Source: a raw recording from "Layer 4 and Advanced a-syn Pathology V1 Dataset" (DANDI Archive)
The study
Alpha-synuclein preformed fibrils, which seed Lewy-like aggregates, were injected into mouse primary visual cortex (V1), and neuronal calcium was imaged there in vivo, in layer 4 at 3-6 months and in another mouse line at a later stage. The collection was made to follow activity as pathology develops.

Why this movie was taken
It is one of many recordings, not chosen for what it shows. It is a visual stimulation run (labelled DG, read as drifting gratings) in live Scnn1a-Cre:GCaMP8s mouse 1461, 4 months after injection; the file does not say whether fibrils or control. Two-photon imaging of GCaMP8s, targeted mainly to layer 4 excitatory neurons: brighter when they fire; aggregates are not labelled. Left: fluorescence, fixed contrast. Right: same field, dF/F against each pixel's 30th percentile in this clip, 0% (black) to +57% (white); fine speckle is noise, embossed edges are tissue motion. Raw frames 405-1004 of 1500 at 10 Hz, 4 averaged per frame (0.4 s), 0-59.6 s; brief events are blurred in time. Rigidly aligned, smoothed, bleaching uncorrected. Stimulus times and scale are not stored; orientation may be rotated or mirrored.

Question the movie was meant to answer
Which labelled cells, if any, change in calcium signal during the visual stimulation run, when, where, and how much together?

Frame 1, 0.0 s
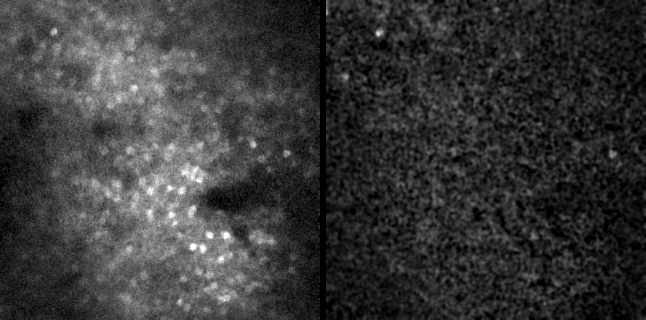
The excitatory neurons of layer 4 in mouse V1 are the cortex's main receivers of visual input from the thalamus, which they amplify through local recurrent connections and pass on, largely to layer 2/3. When one fires, calcium enters through voltage-gated channels and GCaMP8s brightens, rising quickly and fading over some hundreds of milliseconds, so each 0.4 s frame sums brief bursts. In mouse V1, cells preferring different grating directions are intermingled, so a grating should recruit a scattered subset, while the neuropil, which pools many cells' dendrites and axons, can respond to gratings more reliably than single cells (shown in layer 2/3, PMC5519560). A shift in arousal or locomotion could also lift cells and neuropil together. The run asks which pattern appears; whether this animal carries fibril-seeded pathology is unknown.

At this moment few cells are active, but a weak shared signal is already present: dF/F is raised by several per cent across most of the field. Small round somata are packed within hazy labelled neuropil, and the dark, cell-free gap among them is probably a blood vessel or its shadow. The brightest somata, clustered beside and below that gap, barely stand out in dF/F, so their brightness reflects high indicator content or steady resting calcium rather than a fresh transient. Only a few well-separated cells rise above the shared level: one clearly, near a corner of the field, and weaker ones near opposite edges. That suggests sparse, independent firing over a weak common elevation.

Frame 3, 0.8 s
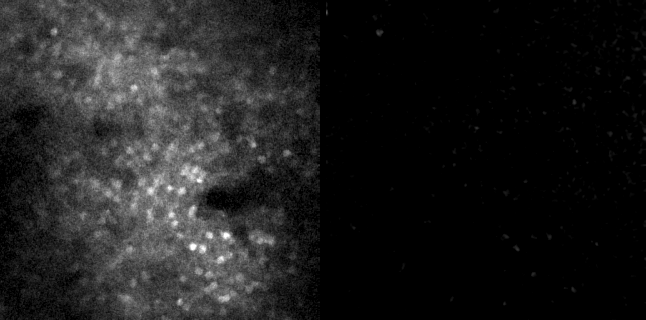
The layer 4 network is coming off a weak, shared elevation. The faint diffuse dF/F that covered neuropil and cell bodies at the start thins at 0.4 s, earliest on the side around the cell-free gap, and by 0.8 s the whole field has sunk to about 10% below its usual level. The fall is probably calcium clearing from dendrites and axons as common input wanes; its speed fits GCaMP8s decay and is too fast for ordinary bleaching. The somata neither blur nor shift as it falls, so a focal change is less likely, and without stimulus times I can't call it the end of a grating response.

The individually active cells look quieter mainly because this shared signal drops beneath them. The corner neuron, compared with its own surroundings, fades only from about 15% to 10%, so it may still be firing weakly. The weaker ones near opposite edges are both faint at 0.4 s and lost by 0.8 s. The brightest somata by the gap stay bright without clear transients, which still fits high indicator content or steady calcium.

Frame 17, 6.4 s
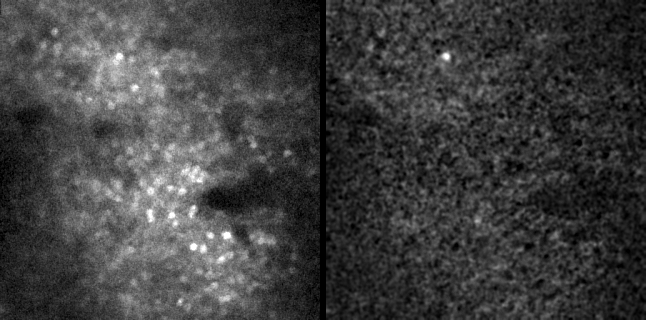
Layer 4 neurons are firing sparsely and in turn, with no sign of shared recruitment. The corner neuron is active again from 1.6 to about 4 s, sinks to the level of its surroundings by 4.8 s and recovers at 5.6 s before being partly lost in the background. A neuron near the opposite edge peaks around 2.8 s and is gone by 5.6 s, and another at the field margin is strongest near 3.2-3.6 s. A neuron in the upper cluster is faint at 4.4 s and clear from 5.6 s to now, while its neighbours stay near baseline. Signals this long outlast a single GCaMP8s decay, so repeated spiking probably sustains them. Different grating preferences could explain the staggering, but so could spontaneous firing.

The diffuse haze rises and falls repeatedly, sinking again near 5.6 s and peaking at 6.4 s. Its size follows the tissue's own brightness, with much less change in absolute light over the dark gap, which argues against stray light added evenly to the picture. Shared neuropil activity is the simplest reading, though a field-wide change in how much light gets through the tissue would look similar.

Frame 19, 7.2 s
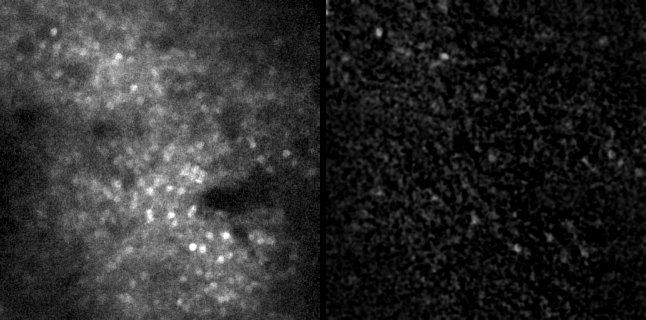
Activity is passing between individual layer 4 neurons while the diffuse signal around them falls. The upper-cluster neuron is past its peak: it stays strong at 6.8 s, then drops clearly by 7.2 s, as expected if its spiking has slowed and calcium is being pumped out, although losing the surrounding haze accounts for part of the drop. Meanwhile the corner neuron, nearly hidden in the haze at 6.4 s, climbs back to a distinct signal. Because it brightens as the background falls, a field-wide brightness change cannot explain it; renewed firing in that cell probably does. This overlap could reflect different inputs or preferences, but it does not show that one cell drives the other.

The haze falls over both frames across most of the field, leaving few cells above baseline. Neuropil calcium falling as shared input wanes would fit; slight diagonal streaking at 7.2 s shows that the tissue also moved a little. One bright soma below the gap shows a weak rise at 7.2 s, too brief so far to call a transient.

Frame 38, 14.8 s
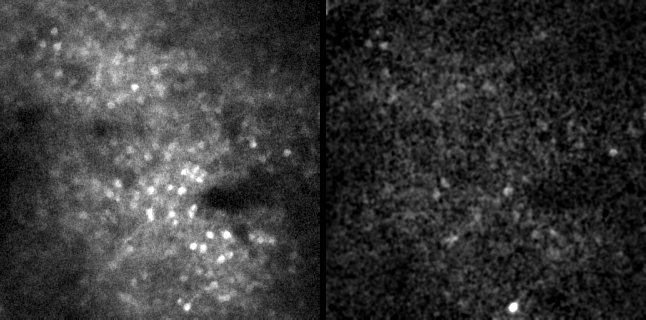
Layer 4 activity is still sparse and moves from cell to cell, but some of it now recurs locally. The corner neuron that was rising at 7.2 s is lost by 8.4 s and active again from 10.0 to 11.2 s. An adjacent neuron jumps at 12.0-12.4 s and peaks near 12.8 s, both are up at 13.6 s, and by 14.8 s they have weakened while a third neighbour is visible. Shared thalamic or recurrent input could produce this, but so could chance. Near the opposite edge, two neurons rise together at 11.2 s, and the outer one is up again at 14.8 s.

The largest response so far is a cell at the field margin that jumps between 13.6 and 14.8 s, probably from repeated spikes. It far exceeds the haze, so diffuse input or focal motion cannot account for it. A neuron far below the gap is briefly up at 8.4 s, and two of the bright somata near the gap show brief rises at 8.4 and 13.6 s, so high resting signal is not the whole story for them.

The shared signal dips to about 10% below its usual level at 9.2 s, returns by 12.0 s, is low near 13.6 s and is up again from 14.4 s, as repeated common input to the neuropil would produce.

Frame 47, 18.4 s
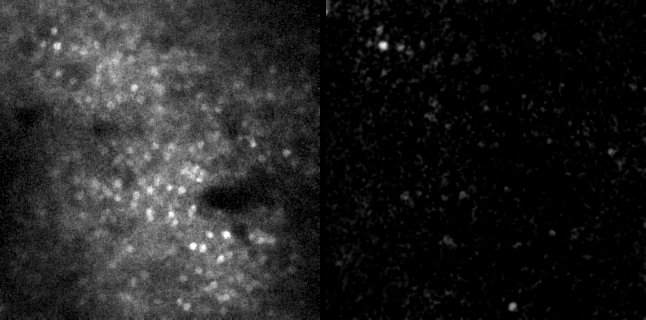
Layer 4 neurons are now being recruited in small local groups, while the cell at the field margin winds down. That cell stays bright through 16.8 s and is weak but still visible at 18.4 s, far longer than one burst's GCaMP8s decay, so it probably kept spiking.

Beside the gap, four nearby somata are up together at 16.8 s, two of them already rising at 16.4 s. By 17.2 s one has strengthened and the rest have faded; it then halves by 18.0 s but stays weakly raised above its surroundings. In the outer upper cluster, several neurons are active together at 17.2 and 17.6 s. They then dim as the neuron next to the corner cell, the same one that fired at 12.4-13.6 s and only weakly raised since, jumps at 18.0 s to become the brightest cell and remains so at 18.4 s. Shared thalamic or recurrent input could bring such neighbours up together, though chance overlap remains possible.

The haze peaks near 15.2 s, dips, partly returns at 16.8 s, then collapses. The outer-cluster neuron brightens against this fall, so its signal is probably its own firing.

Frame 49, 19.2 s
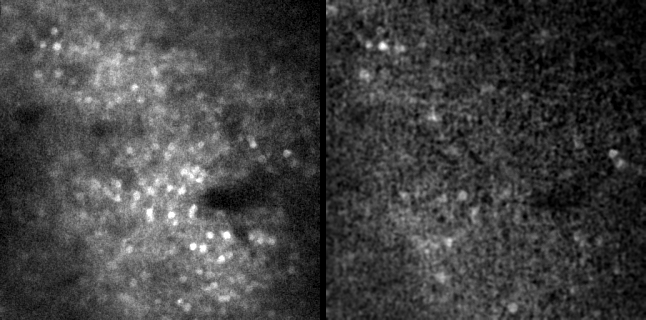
Layer 4 swings back from near-silence into a shared, weak elevation, with a few neurons rising above it. The diffuse dF/F returns at 18.8 s on the side away from the cell-free gap and covers nearly the whole field by 19.2 s. Neuropil calcium driven by common thalamic or arousal-linked input could do this. The arrangement of the somata is unchanged and sharp, so a focal shift is a poor explanation.

The local signals are more informative. Near the opposite edge, the outer of the two neurons that rose together at 11.2 s stands out again, but now with a different, touching neighbour, while its earlier partner is barely raised. The same cell can therefore overlap with different neighbours, which fits partly shared input or chance better than a fixed pair. In the upper cluster the leading neuron stays bright as other neurons nearby emerge. A small patch below and beside the gap brightens from 18.8 s. The margin cell keeps declining despite the rising haze, as expected if its spiking has largely stopped.

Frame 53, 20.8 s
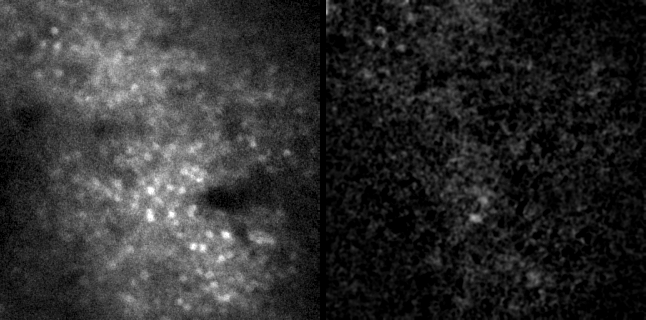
The shared elevation in layer 4 weakens to about half by 20.0 s, and then the tissue itself moves, so later changes say less about firing. As the haze thins, the patch below and beside the gap fades with it, as expected if common input wanes and calcium clears. Of the two touching neurons near the opposite edge, one is still clear at 19.6 s, both are only traces at 20.0 s, and they are lost afterwards. The leading neuron in the upper cluster declines while nearby cells stay weakly visible, so their activity probably outlasts the peak of the shared signal.

At 20.4 s somata across the field smear along one diagonal and dF/F becomes embossed, which indicates brain movement. At 20.8 s several bright cells remain blurred or dimmer, so a focal shift probably contributes to the widespread loss of dF/F. The new bright spots beside the gap could be neurons firing, but displaced bright somata would look similar, so I would not count them as recruitment. A body movement could cause such motion, but behaviour isn't recorded here.

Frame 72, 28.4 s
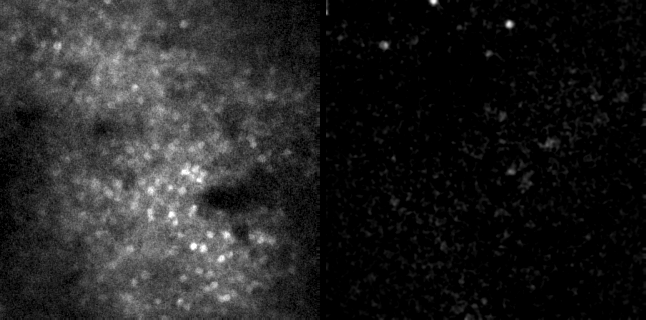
Layer 4 returns to sparse, strong firing in single neurons while the shared signal sinks to its lowest level so far. The somata are sharp again by 22.0 s. One of the doubtful spots beside the gap is still there, so motion alone probably doesn't explain it. The outer upper-cluster neuron is strongly active from 21.6 s. By 23.2 s a distant cell near the field margin and one of the bright somata beside the gap have joined it, all reaching the display ceiling, so their true peaks are unknown.

The field then falls to about 18% below its usual level at 25.6 s while these three remain visible, so their signals are their own spiking. They dim over seconds, probably as firing tapers and calcium is pumped out, helped by the falling background. Dips of the shared signal have so far tended to recur about every 4 s, a regularity that repeated stimulus presentations could impose on the neuropil.

By 28.4 s the outer-cluster and near-margin neurons have brightened again with little local haze, and another cell at the very edge has become strong since 28.0 s; the gap neuron is only faint. The repeated pairing hints at shared drive across distance, such as a grating both cells prefer, but two overlaps could be chance.

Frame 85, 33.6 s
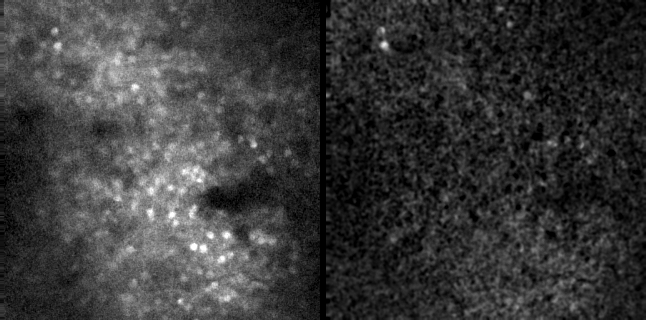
Layer 4 neurons that seemed paired now differ in how strongly they fire. The near-margin neuron stays well above its surroundings throughout, and its apparent dimming at 29.2 s and return by 30.0 s mostly follow the shared signal, so its spiking probably continues; the outer-cluster neuron is only weakly raised. They then change places: the near-margin cell fades from 32.8 s as the outer-cluster cell strengthens modestly. By 33.6 s the adjacent corner neuron, which had sunk well below its own baseline, is visible again. Different grating preferences could produce this, but so could spontaneous firing.

The field stays low from 28.8 to 30.8 s, peaks near 31.2 s, strongest on the side away from the gap, and is low again by 32.8 s. Two neurons beyond the gap stand above it at 31.2 and 32.0 s, then largely fade with it, as common input waning would predict, though chance overlap remains possible. The neuron far below the gap that was up at 8.4 s is briefly up again at 32.4 s.

The haze returns at 33.6 s. Dark flecks border some somata, so slight motion may add to it, but the outer-cluster rise began earlier, supporting real firing there.

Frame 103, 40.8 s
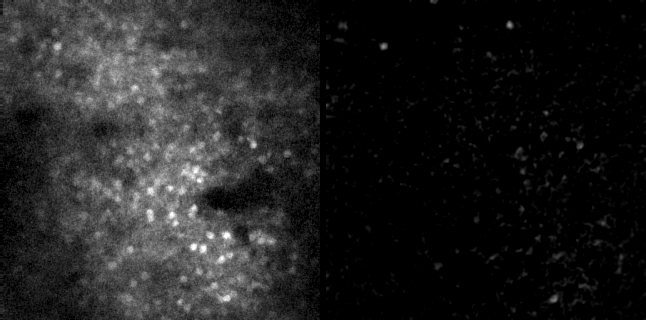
Layer 4 neurons fire in a scattered volley, then activity narrows to two distant cells that overlap again. At 34.0 s, as the shared signal reaches its highest so far, two neurons on the near side of the gap jump to the display ceiling and another rises below it; by 34.8 s one near the opposite edge has joined. Somata look slightly stretched diagonally from 34.0 to 34.8 s, so motion may exaggerate some of them, but the two strongest far exceed the haze. One remains strong at 36.0 s and fades through 38.4 s, probably real spiking. The corner neuron also persists to 34.8 s.

The near-margin neuron is up again by 36.0 s and the outer-cluster neuron by 36.4 s. Both stay high at 38.4 s and dim by 39.6 s; by 40.8 s much of their further loss is the falling haze. This third overlap revives the idea of shared drive, though their earlier swap argues against tight coupling.

The neuron far below the gap fires from 36.0 to 37.6 s and again from 40.4 s; with 32.4 s before, its onsets are about 4 s apart, as a cell driven by a repeated stimulus would be. One cell beyond the gap and one at its tip flash together at 37.6-38.0 s, probably short bursts. The haze is low at 36.4-37.2 s, returns mainly below the gap, then collapses by 40.8 s.

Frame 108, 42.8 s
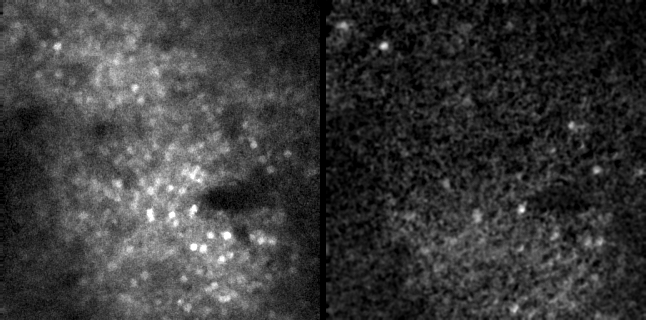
Layer 4 moves from near-silence back into a shared elevation, with a few neurons leading it. The outer-cluster neuron, only a trace at 41.2 s, rises again from 41.6 s and is brightest near 42.4 s, and a neighbour toward the corner rises with it. Both start before the haze returns, so their own renewed spiking is the likely source. The near-margin neuron stays faint this time, which weakens the case for shared drive between it and the outer-cluster cell.

The diffuse signal appears at 42.0 s and builds, strongest below the gap, as neuropil receiving common thalamic or arousal-linked input could do; the somata keep their sharpness and arrangement, which gives no support to a focal shift. As it grows, a bright soma at the gap's edge climbs from a trace to a clear signal, another soma nearby rises by 42.4 s, and two cells beyond the gap stand out by 42.8 s. By contrast, the neuron far below the gap, active through 41.6 s, fades as the haze rises, so the recruitment is selective and this cell is active at a different phase from the neuropil.

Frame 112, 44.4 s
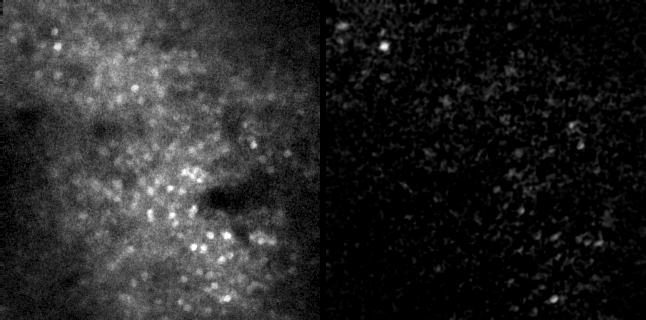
The shared elevation in layer 4 peaks near 43.2 s, lingers unevenly, then collapses within one frame by 44.4 s. Calcium falling in the neuropil with fast GCaMP8s decay could do this; the somata keep the same arrangement and sharpness through the fall, so a focal shift is not needed. One soma beside the outer-cluster neuron, the corner cell, appears as a dark spot in dF/F at 43.2-43.6 s. It has been below its own baseline since about 38 s, through haze highs and lows alike, and recovers from 44.0 s while the haze is still up. Its neighbours do not change with it, so low calcium in that one cell explains it better than a moving plane.

Some other neurons also behave individually. The outer-cluster neuron dips, then brightens at 44.0 s and stays bright through the collapse, probably from renewed spiking. Beyond the gap, one neuron strengthens and a neighbour joins it; both weaken by 44.4 s, while the other cell active there earlier fades sooner. The gap-edge soma drops sharply by 43.6 s, before the collapse. Far below the gap, one cell fades after 43.6 s as the cell that fired near 36 and 41 s returns at 44.0 s, again about 4 s after its last rise.

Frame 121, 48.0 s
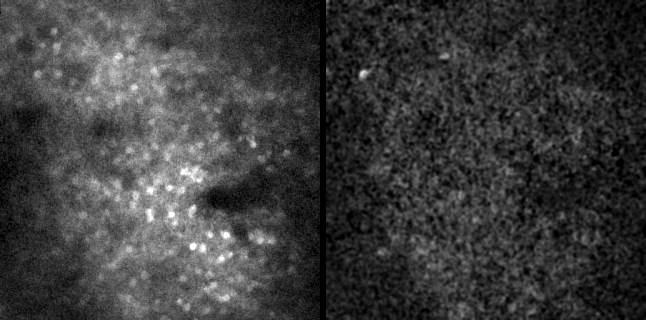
Layer 4 falls almost silent, then a new set of neurons takes over before the shared haze is fully back. The field sinks to about 12% below its usual level at 45.2 s, some 4 s after its low at 41.2 s. The outer-cluster neuron drops by 44.8 s and is a trace at 45.6 s, as expected once its spiking slows and calcium is cleared. A soma at the gap's edge is briefly visible at 44.8 s, when almost nothing else is, so it is probably firing on its own.

From 46.0 to 46.4 s the corner neuron beside the outer-cluster cell and two cells farther inward in the upper cluster rise together, along with weaker cells beyond the gap. A different neuron on the cluster's outer side appears at 46.8 s, as haze retreats around the gap, and peaks at 47.2 s. Sequential recruitment by changing input would fit, as would spontaneous firing.

The haze flickers up at 46.0 and 47.2 s and thickens by 48.0 s, while most local signals fade. Neuropil drive is the likelier cause, since the somata hold their arrangement; they look softer at 48.0 s mainly because the neuropil between them is brighter.

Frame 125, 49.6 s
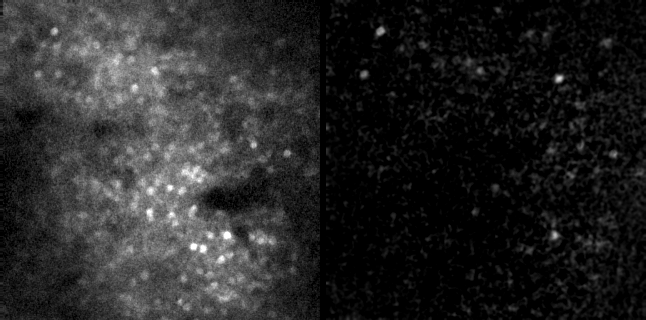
Layer 4's shared elevation clears unevenly as activity passes to a few scattered neurons. The haze thins at 48.4 s, partly recovers at 48.8 s, then retreats toward the side beyond the cell-free gap and by 49.6 s is weak and mostly confined there. Waning neuropil input would do this. The somata look crisper as it falls because the tissue between them dims; their arrangement is unchanged, so a tilt or focal shift is not indicated.

The outer upper-cluster neuron already active at 48.0 s stays strong through 48.8 s, then fades, as expected if its spiking slows. The corner neuron takes over, rising from a trace to a clear signal by 49.2-49.6 s. Beyond the gap, a distant cell emerges at 49.2 s and strengthens against the falling haze, so renewed firing is likely in both. A bright soma just below the gap jumps at 49.2 s and is already dimmer at 49.6 s, probably a short burst. Their near-coincidence could reflect shared visual drive, but one overlap cannot distinguish that from chance.

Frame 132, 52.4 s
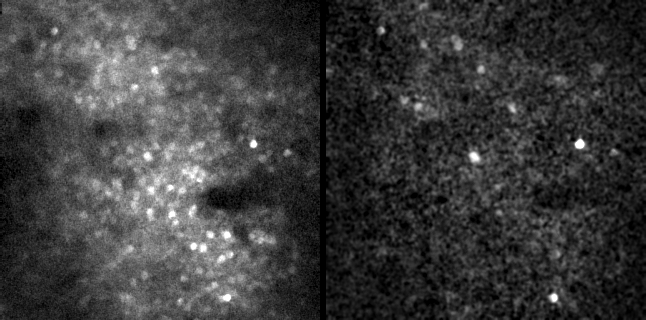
Layer 4 passes activity to a pair beyond the gap, the two neurons that rose together at 11.2 s, then ends with several scattered neurons recruited almost at once. The pair appears at 50.0 s and stays visible through the near-total loss of haze at 51.2 s, so its signal is probably its own spiking. The neurons then diverge: the outer one weakens from 51.6 s while the inner one climbs to the display ceiling by 52.0 s and stays there, as expected if only it keeps firing. The two can therefore overlap repeatedly without sharing their whole response.

A neuron between the upper cluster and the gap flares at 52.0 s and is dimmer at 52.4 s, a slackening of its firing rather than a complete stop. At 52.4 s two others jump: one nearer the gap, which also fired at 34.0 s, and the cell far below it that fired near 36, 41 and 44 s. Upper-cluster cells brighten weakly. Haze is rising too, but these two jumps far exceed it. Common visual or arousal-linked input could explain such scattered recruitment, as could coincidence; the far-below cell's return at a multiple of 4 s favours a repeating input to it. The soma just below the gap is lost by 50.0 s, supporting a short burst.

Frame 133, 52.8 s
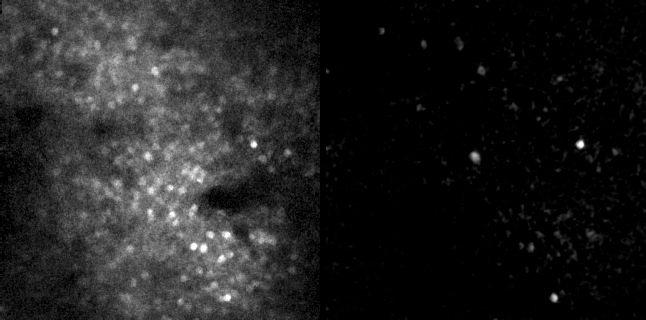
The shared elevation in layer 4 collapses within 0.4 s, leaving the neurons that were firing on their own. The whole field drops by about 17% of its usual level, the fastest fall so far, with only weak patches left around and beyond the gap. Waning neuropil input with fast GCaMP8s decay could produce this; the somata stay sharp and in place, so a focal shift finds no support.

The inner neuron of the pair remains the brightest cell, so it has probably kept spiking. The two neurons that jumped at 52.4 s look dimmer but are still clear. Losing the haze accounts for most of that drop, and against their surroundings neither has fallen much, so their firing may not have stopped yet. Several upper-cluster cells persist faintly without the haze, so their weak rise was probably their own activity rather than background. The neuron that flared at 52.0 s sinks out of the dF/F display mainly because the field falls; it is still slightly raised above its surroundings, consistent with firing that is winding down.

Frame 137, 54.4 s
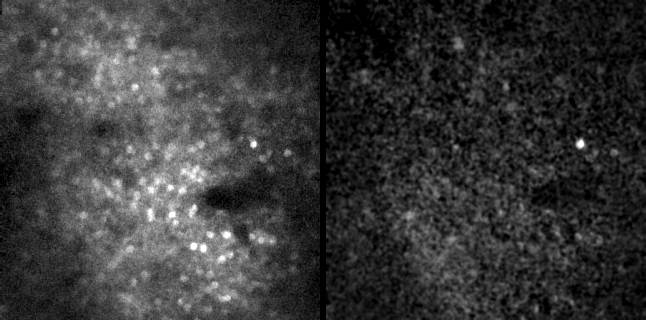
Layer 4 falls nearly silent, then a shared elevation returns while one neuron stays active throughout. The field is about 11% below its usual level at 53.6 s. The cell far below the gap fades sharply by 53.2 s and is a trace at 53.6 s. The other neuron that jumped with it, nearer the gap, declines more gradually, as expected if both had burst and were clearing calcium. Upper-cluster signals also wane, while two adjacent bright somata below the gap stay weakly raised before being lost in the haze.

The inner neuron of the pair dims by 53.6 s, then returns to the display ceiling at 54.4 s. Much of that swing is the shared signal falling and returning, but it also gains modestly on its surroundings, so it probably never stopped firing and picks up slightly; its outer partner remains only a trace.

The haze starts patchily at 54.0 s and covers most of the field by 54.4 s. Common thalamic or arousal-linked input could drive it, and the somata keep their arrangement, so motion or focus is a weak alternative. I would not yet count the faint new spots as recruitment.

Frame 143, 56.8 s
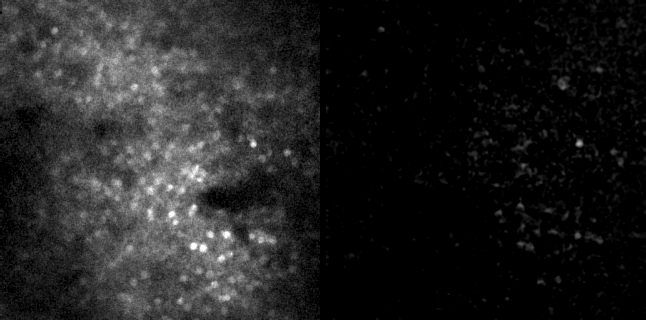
Layer 4's shared elevation peaks and breaks up while a small group beyond the gap fires together and then quiets. The inner neuron of the pair holds at the display ceiling through 56.0 s, so it probably kept spiking. It dims at 56.4 s and is modest by 56.8 s, as expected when firing slows and calcium is cleared. Its outer partner and the cell touching that partner, the two that overlapped at 19.2 s, rise by 55.2 s and remain up at 56.0 s before fading, so the pair overlaps again despite its earlier divergence, which is compatible with partly shared input.

Two other neurons peak as the haze falls, so renewed spiking is likely: the corner neuron at 56.0 s, and one beyond the gap, already visible at 55.2 s, at 56.4 s.

The haze is highest at 55.2 s, about 15% above the usual level, and by 56.8 s only patches remain around and beyond the gap. Waning neuropil input could do this. A dark spot in dF/F near the corner neuron at 55.2 s marks the outer-cluster cell, now quiet after long firing rather than moved. Diagonal embossing at 56.0 s suggests a little motion then, but the overall rise and fall keep the same sharp somata.

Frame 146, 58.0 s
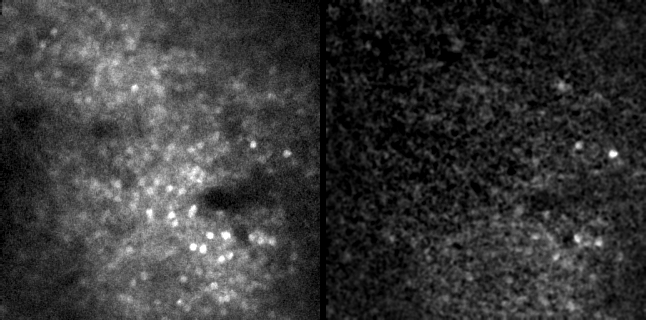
Layer 4 nearly falls silent, then a shared elevation returns as a few neurons on the gap side of the field fire well above it. The haze is almost gone at 57.2 s, yet the inner neuron of the pair beyond the gap stays moderately raised and remains so through 58.0 s, so its signal is probably its own spiking. Its outer partner, only a trace until then, jumps at 57.6 s and reaches the display ceiling by 58.0 s. This far exceeds the haze and suggests sustained firing. The pair thus overlaps again, now with the outer neuron leading, which is compatible with partly shared input but not with one common response.

Two other neurons, on the opposite flank of the gap, are recruited in turn: the inner one from 57.2-57.6 s and the outer one clearly by 58.0 s. They have not been a conspicuous pair before, so this overlap could be chance.

The haze returns at 57.6 s and thickens below the gap, as neuropil drive could do. A dark spot beside the inner of these two new cells suggests a slight shift, so its gain may be somewhat exaggerated.

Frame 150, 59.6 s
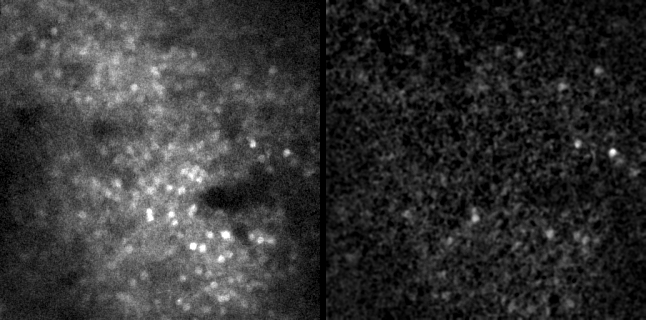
Layer 4's shared elevation spreads to most of the field by 58.4 s, peaks at 58.8 s and falls by about half by 59.6 s, leaving several neurons active in their own right. Waning common input to the neuropil would explain this, and the somata keep their arrangement, so a focal shift is not needed.

Activity moves along the gap side. The bright soma below the gap jumps at 58.4 s and fades after 58.8 s, probably a short burst, though its crescent-shaped dF/F suggests motion exaggerates it. Of the two cells on that flank, the inner one weakens first, the outer one after 58.8 s. Two touching somata on the other side of the gap rise together, peak near 59.2 s and remain visible as the haze thins. Beyond the gap, the outer neuron of the pair stays high throughout, so it probably kept spiking, and its inner partner remains weaker.

Across the clip, sparse, staggered firing with occasional local overlap is well supported. The shared signal rose and fell about every 4 s, swinging roughly 10% on average and keeping its phase for the full minute, and one neuron far below the gap fired at matching intervals. That regularity suggests a repeating stimulus cycle, but without stimulus times neither grating tuning nor any effect of pathology can be inferred.

